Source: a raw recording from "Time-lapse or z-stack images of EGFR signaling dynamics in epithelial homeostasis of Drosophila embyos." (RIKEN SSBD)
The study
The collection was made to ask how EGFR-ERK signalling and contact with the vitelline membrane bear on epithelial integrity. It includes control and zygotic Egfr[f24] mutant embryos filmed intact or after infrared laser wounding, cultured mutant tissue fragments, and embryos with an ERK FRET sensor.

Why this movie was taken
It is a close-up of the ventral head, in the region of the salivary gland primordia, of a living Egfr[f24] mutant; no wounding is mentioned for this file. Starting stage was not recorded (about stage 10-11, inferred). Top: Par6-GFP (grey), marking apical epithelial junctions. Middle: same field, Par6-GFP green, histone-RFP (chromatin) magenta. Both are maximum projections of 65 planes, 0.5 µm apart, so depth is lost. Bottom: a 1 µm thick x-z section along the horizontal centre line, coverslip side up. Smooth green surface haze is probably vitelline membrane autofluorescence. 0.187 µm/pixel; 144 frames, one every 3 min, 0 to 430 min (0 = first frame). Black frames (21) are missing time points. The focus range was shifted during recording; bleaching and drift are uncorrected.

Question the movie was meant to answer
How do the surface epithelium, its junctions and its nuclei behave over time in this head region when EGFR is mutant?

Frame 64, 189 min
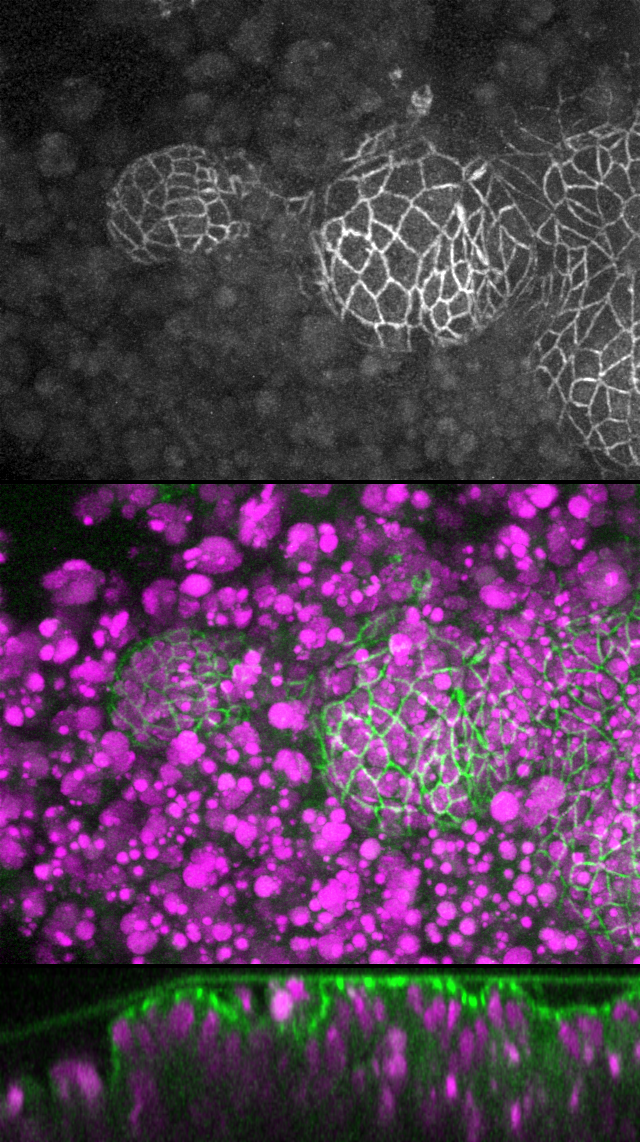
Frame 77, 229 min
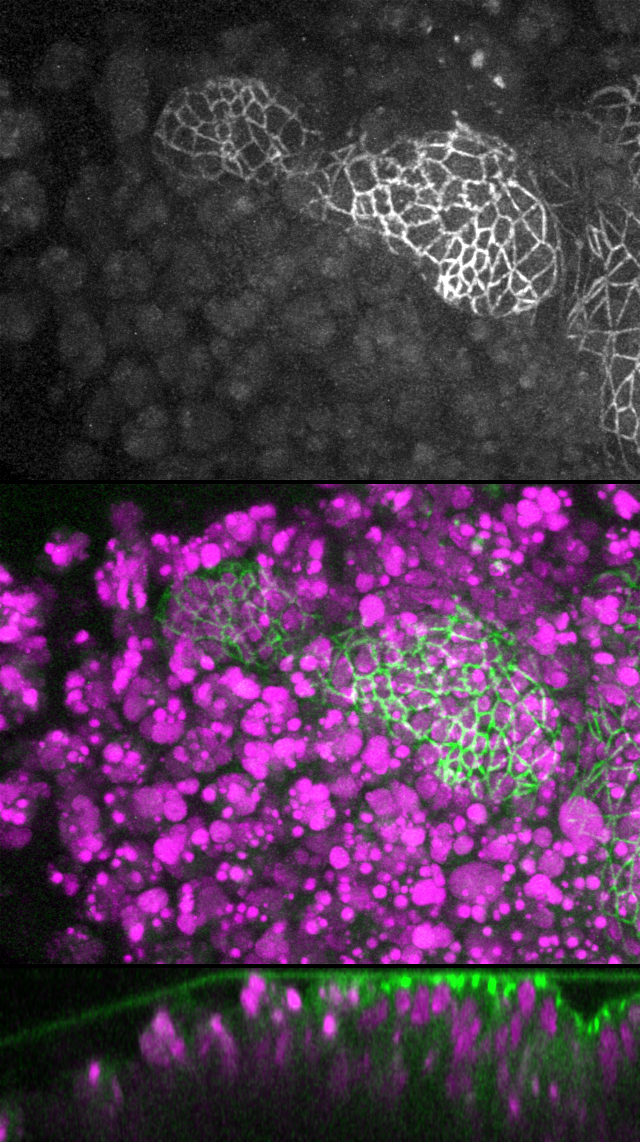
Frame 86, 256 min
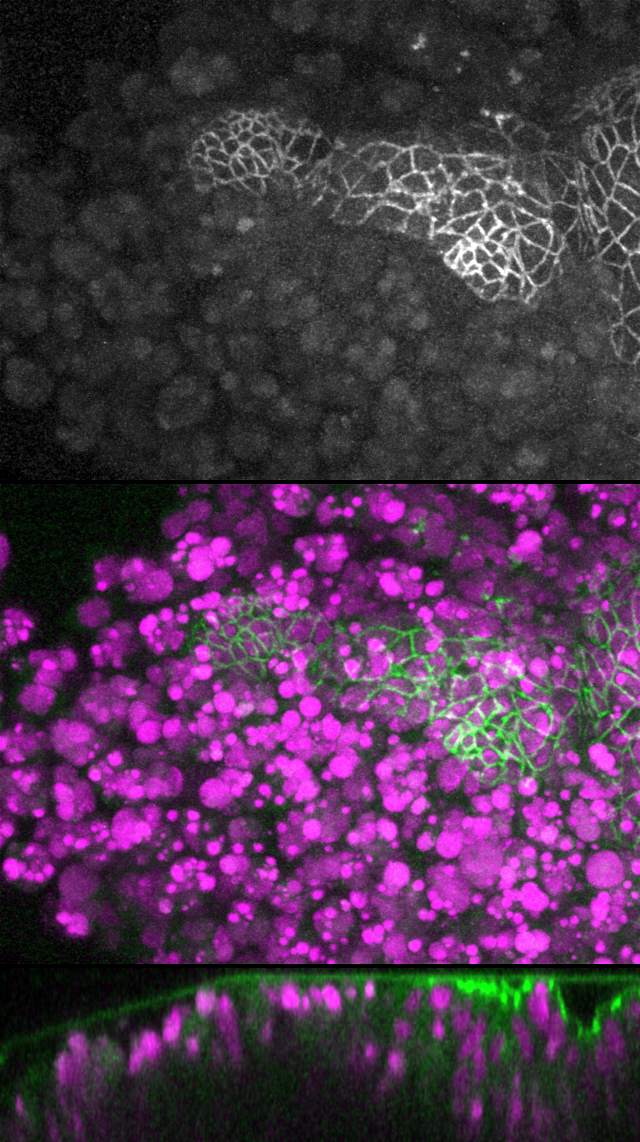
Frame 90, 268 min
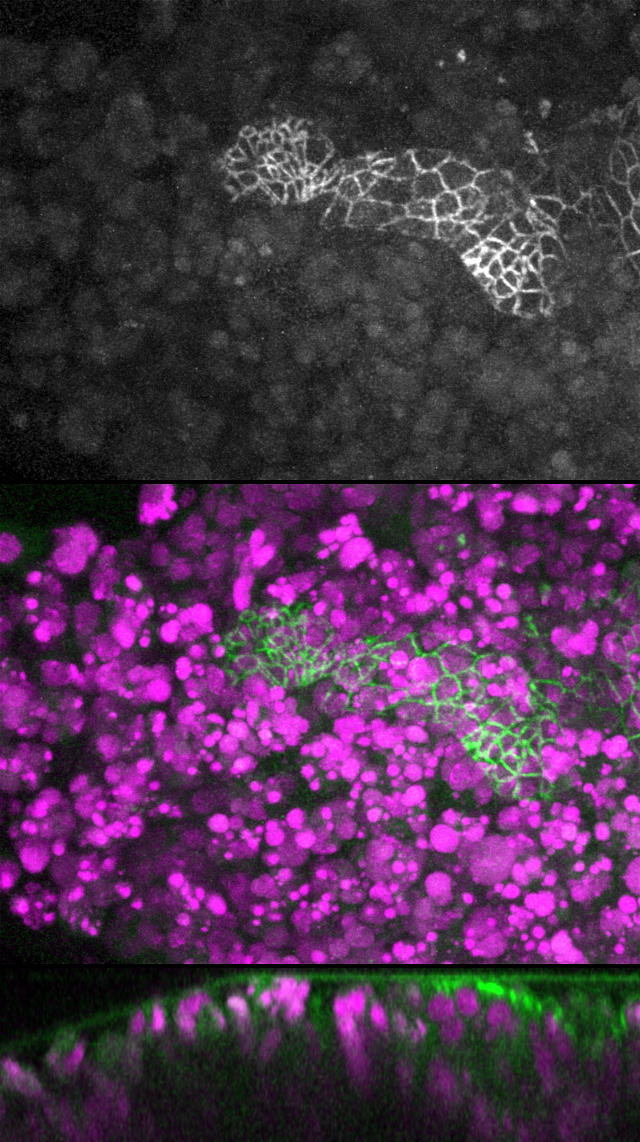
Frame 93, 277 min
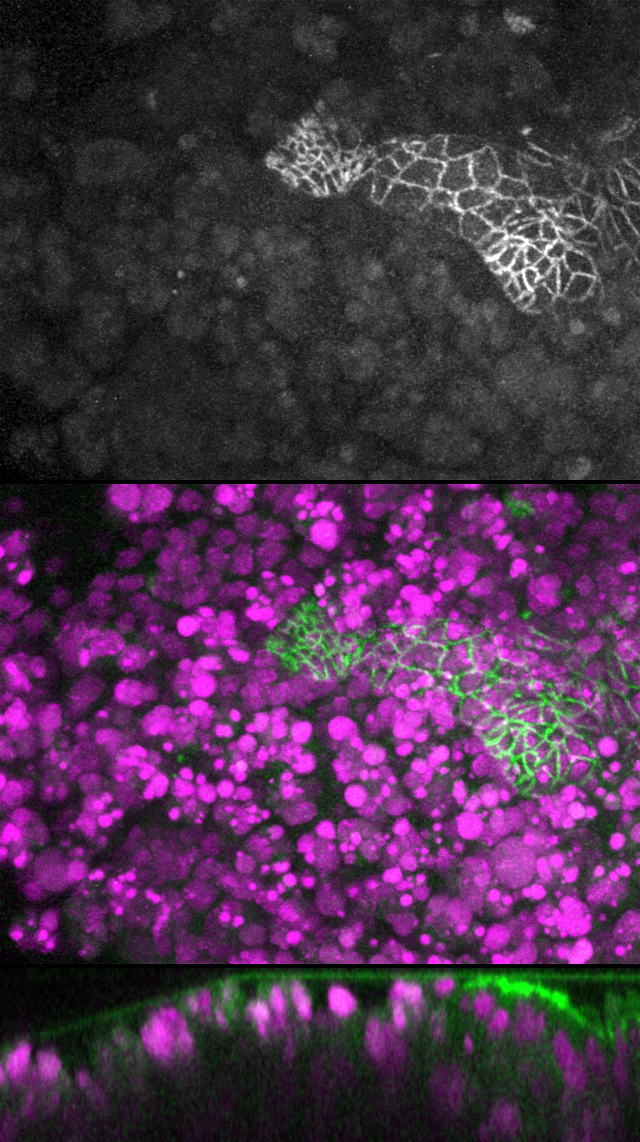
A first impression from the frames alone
Beneath its short-term flexing, the lobe shrinks steadily from a dome to a Par6-dense knot. Seen: across repeated fading and return, the lobe changes from a broad dome (about 183 to 207 min) to a cap near 12 µm at 289 min, about 10 µm at 304 min and about 6 µm at 337 min, with ever denser Par6-GFP, while the patch's other end re-expands. Inference: an unsupported piece with few attachments may contract its apical face into a knot instead of spreading over the gap. Progressive tucking under or curling would also shrink the projected area. Later Par6-rich clumps could be similar end states, but no lineage links them.

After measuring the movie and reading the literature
A dying head's surviving skin flap cinches up
In one fly embryo lacking the EGF receptor, a small surviving flap of head skin on a narrow neck shrank about five-fold in two hours as the outer faces of its cells became roughly three times smaller, while the adjoining skin changed much less; why it shrank was not tested.

What cannot be settled here comes first: this is one lobe in one embryo, with no myosin marker, no control head, no image stack and no secure tracking of individual cells. What the lobe does can be measured; why it does so cannot.

By three hours most of the mutant head surface has broken down, but a small dome of epithelium survives at the end of a narrow neck joining it to a larger patch. I followed it from frame 62 to 114. Its projected area fell from 516 µm2 at 189 min to 156 at 285 and 102 at 306 min; automatic masks agree in direction. The decline is not steady. The dome holds its size until about 228 min, shrinks fastest at 252-285 min, re-opens as a ring at about 291 min, then closes again. Nor does it become ever denser: junction brightness doubles at first, but relative to the neck it later fluctuates without trend.

Until 285 min the individual cells shrink. The median central apical face goes from 10.9 to 3.4 µm2, a 2.5- to 4.6-fold fall across six segmentation settings, while aspect ratio stays near 1.5. Could the projection produce this? When I squashed early images three-fold in one direction, to mimic a tilting sheet, aspect ratio rose to 1.8-3.0 in all six trials; shrinking them evenly left it near 1.5 and lost about as many cell regions as observed. Moderate tilt could escape this test. The adjoining patch in the same frames changed only from 10.0 to 7.8 µm2, against focus or bleaching. Apical constriction is therefore the best reading for this phase, at about 65%.

After 288 min I cannot separate constriction from tucking under, cell loss and lack of resolution: regions fall to about ten and the bright material becomes a crescent.

That isolation triggers contraction is an inference. A normal head placode could look the same. In two other mutant films no dome-to-knot sequence was traced; one island simply broke up, although compact clumps of unknown origin occur in the head film.

The source paper, PMC10108703, describes extrusion, collapse and folding explants, not this remnant, in the passages read. The nearest opened result is the cyst-like epidermal groups in crumbs-deficient embryos (PMC5829512); actomyosin-driven break-up of amnioserosa is related (PMC4718732), and Egfr represses myosin expression in dorsal tissues (PMC3620322). I rate this a new case of a known kind.

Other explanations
1) Tilt, curling or tucking: about 20% as main cause up to 285 min, given the squash control; a moderate contribution is not excluded, and after 288 min the ring and one-sided crescent make it likely.
2) Cell extrusion or loss: about 10% as main cause up to 285 min; probable contributor later, with condensed nuclei around and over the lobe.
3) A programmed head placode doing its normal constriction: about 20% as the reason for constriction (overlaps with the best explanation, since the cell-shape change is the same). Not testable without a control.
4) Imaging (focus shift, bleaching, gain, brightness): under 5% for the size change because the adjoining patch in the same frames changes little. Brief fading is probably optical or depth-related.

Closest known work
Nearest opened paper for the shape outcome: PMC5829512 (passages): crumbs-deficient ventral epidermis breaks into polarised cyst-like groups, linked to abnormal actomyosin; same kind of sheet-to-compact-group change, different gene and region. What is left as new: a time course of one Egfr-mutant head remnant with apical area per cell.
PMC10108703 (opened, source): same mutant and markers; collapse and folding explants, no island contraction in passages read; argues EGFR promotes contractility.
PMC3620322 (opened, passages): Egfr represses zipper; Egfr mutants show amnioserosa disintegration and uneven contraction or bunching in dorsal epidermis; no islands.
PMC4718732 (opened, passages): overactive actomyosin breaks up amnioserosa in a crumbs mutant; different tissue and gene.
PMC8282337, PMC5282066, PMC5338918 (abstracts in search only): Yurt/Crumbs tension and apical constriction; cysts from interface contractility; normal salivary gland apical constriction.

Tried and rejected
Automatic lobe masks miss dim early edges, so hand outlines were used. The lobe/neck brightness ratio showed no trend, which rejects 'ever denser'. X-z strips cut the lobe only early, so no 3D area. Tracking cells by eye over frames 83-94 was not secure. The far bulb of the patch showed no trend. The clump at upper left from frame 116 is a different object, visible together with the lobe. Frames 116-119 are motion-streaked and were not measured. One-frame cell sizes in the 288-297 min ring rest on 1-8 cells and were not used.

